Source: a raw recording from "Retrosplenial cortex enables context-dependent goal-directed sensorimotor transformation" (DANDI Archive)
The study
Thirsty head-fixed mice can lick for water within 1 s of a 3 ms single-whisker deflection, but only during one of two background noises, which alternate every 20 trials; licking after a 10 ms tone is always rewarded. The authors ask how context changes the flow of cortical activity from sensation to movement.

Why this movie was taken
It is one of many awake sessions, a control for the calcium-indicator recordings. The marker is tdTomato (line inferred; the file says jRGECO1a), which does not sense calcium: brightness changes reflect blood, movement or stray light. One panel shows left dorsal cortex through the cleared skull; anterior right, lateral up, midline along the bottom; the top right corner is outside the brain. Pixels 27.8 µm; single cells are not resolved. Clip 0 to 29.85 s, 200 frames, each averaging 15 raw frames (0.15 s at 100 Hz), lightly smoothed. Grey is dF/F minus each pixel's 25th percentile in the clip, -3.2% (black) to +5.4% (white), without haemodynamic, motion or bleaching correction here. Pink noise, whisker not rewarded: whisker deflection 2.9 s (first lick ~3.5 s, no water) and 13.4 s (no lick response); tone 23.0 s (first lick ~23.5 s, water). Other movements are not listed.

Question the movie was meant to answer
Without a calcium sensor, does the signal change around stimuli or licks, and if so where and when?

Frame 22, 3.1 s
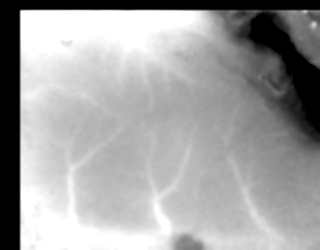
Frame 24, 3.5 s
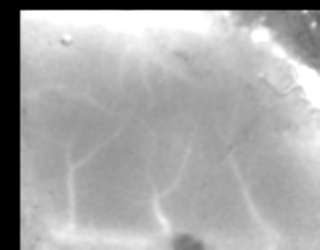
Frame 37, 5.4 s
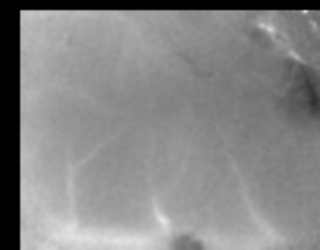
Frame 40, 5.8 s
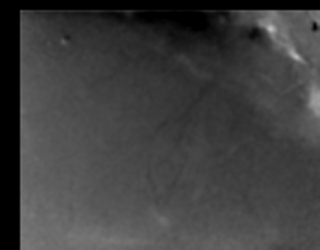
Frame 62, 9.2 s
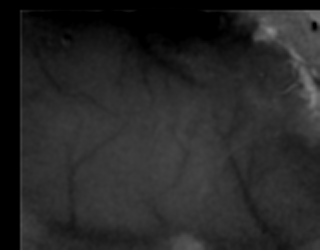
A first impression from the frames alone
The same opposed-border pattern appears between stimulus and first lick, after whisker and after tone. Frames: at 3.1 s (about 0.25 s after the deflection) and 23.3 s (about 0.3 s after the tone) the anterolateral edge goes black, other borders brighten, and the L-shaped line takes nearly the same inverted form, both before the logged lick. The deflection without a lick response shows no such full pattern in its first 0.4 s. Inference: a shared preparatory posture (jaw, whisking or bracing). It falls in the window where the study reads sensory-to-motor flow, so it could pass for choice-related activity. Only two cases here, and the edge also goes black at 16.1 s without a lick.

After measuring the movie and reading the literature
Brain images change just before a lick registers
In two mice whose brain marker cannot sense calcium, all four logged licks examined were preceded within about a second by darkening at the front outer edge of the brain image or brightening at its back and midline, usually both, most likely because movement shifted the brain or the light, although no face video was available to test the cause.

First, what could not be tested: there was no face video, lick-sensor trace, raw fluorescence or whole session. The cause is therefore inferred, and the counts are small.

When a thirsty, head-fixed mouse licks, its face moves before tongue contact is logged. In this tdTomato movie, which cannot report calcium, that interval holds a large optical event. After the whisker deflection at 2.9 s the anterolateral edge falls from +4.75 to -2.14% in one frame while the posteromedial border rises, and both return by 3.45 s. After the tone the change starts at 23.10 s and is full at 23.25 s, but outlasts the first lick by over a second. The two maps correlate at 0.96, helped by clipping. The lateral border, 92-94% clipped, is untested.

Across calcium-insensitive clips, the rise precedes 4 of 4 logged licks (3 clips, 2 mice), and none of 8 trials without a lick matches it. Two of the four were chosen by the first reader. The other two give a joint exact p of 0.0006, or 0.0002 to 0.04 over 18 choices of statistic. In PB197 the rise comes before the no-stimulus trial mark, so it follows neither whisker nor tone.

Several results narrow this. The same map occurs, weaker, at 2.55 and 16.05 s without a logged lick. Of 5 sustained full states in 4 control clips, 1 has no logged lick. The repeats are not identical: one starts with the edge already dark, and in PB197 the lateral border falls. In the 5 licks of two jRGECO1a clips the edge brightens instead, so 0 of 5 show it there; calcium may mask it, which is untested.

Movement that shifts or tilts the brain, or alters rim light, is the best account (about 0.75). Opposed borders, one-frame onset and return within 0.3 s in the whisker trial support it. Rapid venous displacement may contribute, since veins brighten. A posture separate from the lick is not shown: mean jaw opening in the paper comes 103 ms after rewarded whisker stimuli.

Averaging over 0.15 s blurs timing and division by F0 can enlarge rim changes, but neither creates opposite signs. The authors focus on the first 120 ms, before most of this change, and report no evoked dynamics in tdTomato mice.

The nearest paper I opened, PMC12119086, already names licking among the strongest drivers of brain movement. What remains is its rim map and pre-contact timing here, in four licks: a useful quality check more than a discovery.

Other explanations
(1) Separate preparatory posture or bracing (about 0.25). For: in PB197 the edge begins to fall about 0.7-0.85 s before the lick, and in PB196's second session the rise comes about 0.65 s before. Against: unregistered first tongue movements fit as well; the tone state continues through licking. Untested without video.
(2) Fast blood displacement (about 0.15 as main cause; may add). For: veins brighten without a clear two-sided dipole, about 0.15% (whisker) and 0.4% (tone) over the adjacent trough. Against: reversal within 0.3 s in one event is too fast for neurovascular coupling (established knowledge), though not for venous pressure.
(3) Stray light or an object at the rim (about 0.1 alone). Against: midline and veins change together with the edge.
(4) Stimulus-evoked signal (under 0.05). Against: 5 control whisker trials, 4 without a lick, and those 4 reach only 0.17-1.98 SD; PB197's rise has no stimulus.
(5) Chance (about 0.05): the two main-movie cases were selected by the first reader (p = 0.02), leaving 2 independent licks.

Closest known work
PMC12119086 (opened in passages) is nearest. It says, from experience, that chewing and licking, with locomotion onset, are the strongest drivers of brain movement relative to the skull, and measures sensor-sized changes of GFP. Same: activity-independent marker and licking as a source of brain movement. Left as new: a rim map in transcranial tdTomato imaging and its timing before logged contact in 4 of 4 licks.
PMC13313688 (source, opened in passages): same dataset, control image series by caption, no single-trial rim pattern in what I read.
PMC7318612 and PMC11016285 (abstracts only, not opened): z-motion artefacts with motor behaviour; uninstructed movements and performance.

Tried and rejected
Map shape alone: not specific (2.55 and 16.05 s). Black edge alone: also at about 6.3-9.0 s with a dark midline. L line alone: not specific. PB197 scored from its trial mark: rank 0.71, misses the event because it comes earlier. One-frame differences with a 3-frame window: PB196 second session p = 0.475, since its rise is about 0.65 s before the lick; with the posterior border, single-clip p up to 0.17 (PB196) and 0.135 (PB197), joint p up to 0.04. Smallest p per clip is set by window length (0.025 for 5 frames). jRGECO1a clips: p 0.065-0.97, no effect. The 20,000-shift test in a check includes the selected cases and is not relied on.
Processing: averaging 15 raw frames blurs timing by up to 0.15 s but cannot create opposite signs; subtracting a fixed 25th percentile adds no time change; dividing by F0 can enlarge changes at a dim rim, and display clipping flattens peaks and raises map similarity. The excerpts are 30 s, and how they were chosen is unknown. Rigid registration was not run because absolute fluorescence is absent. Searches in checks gave no direct match.

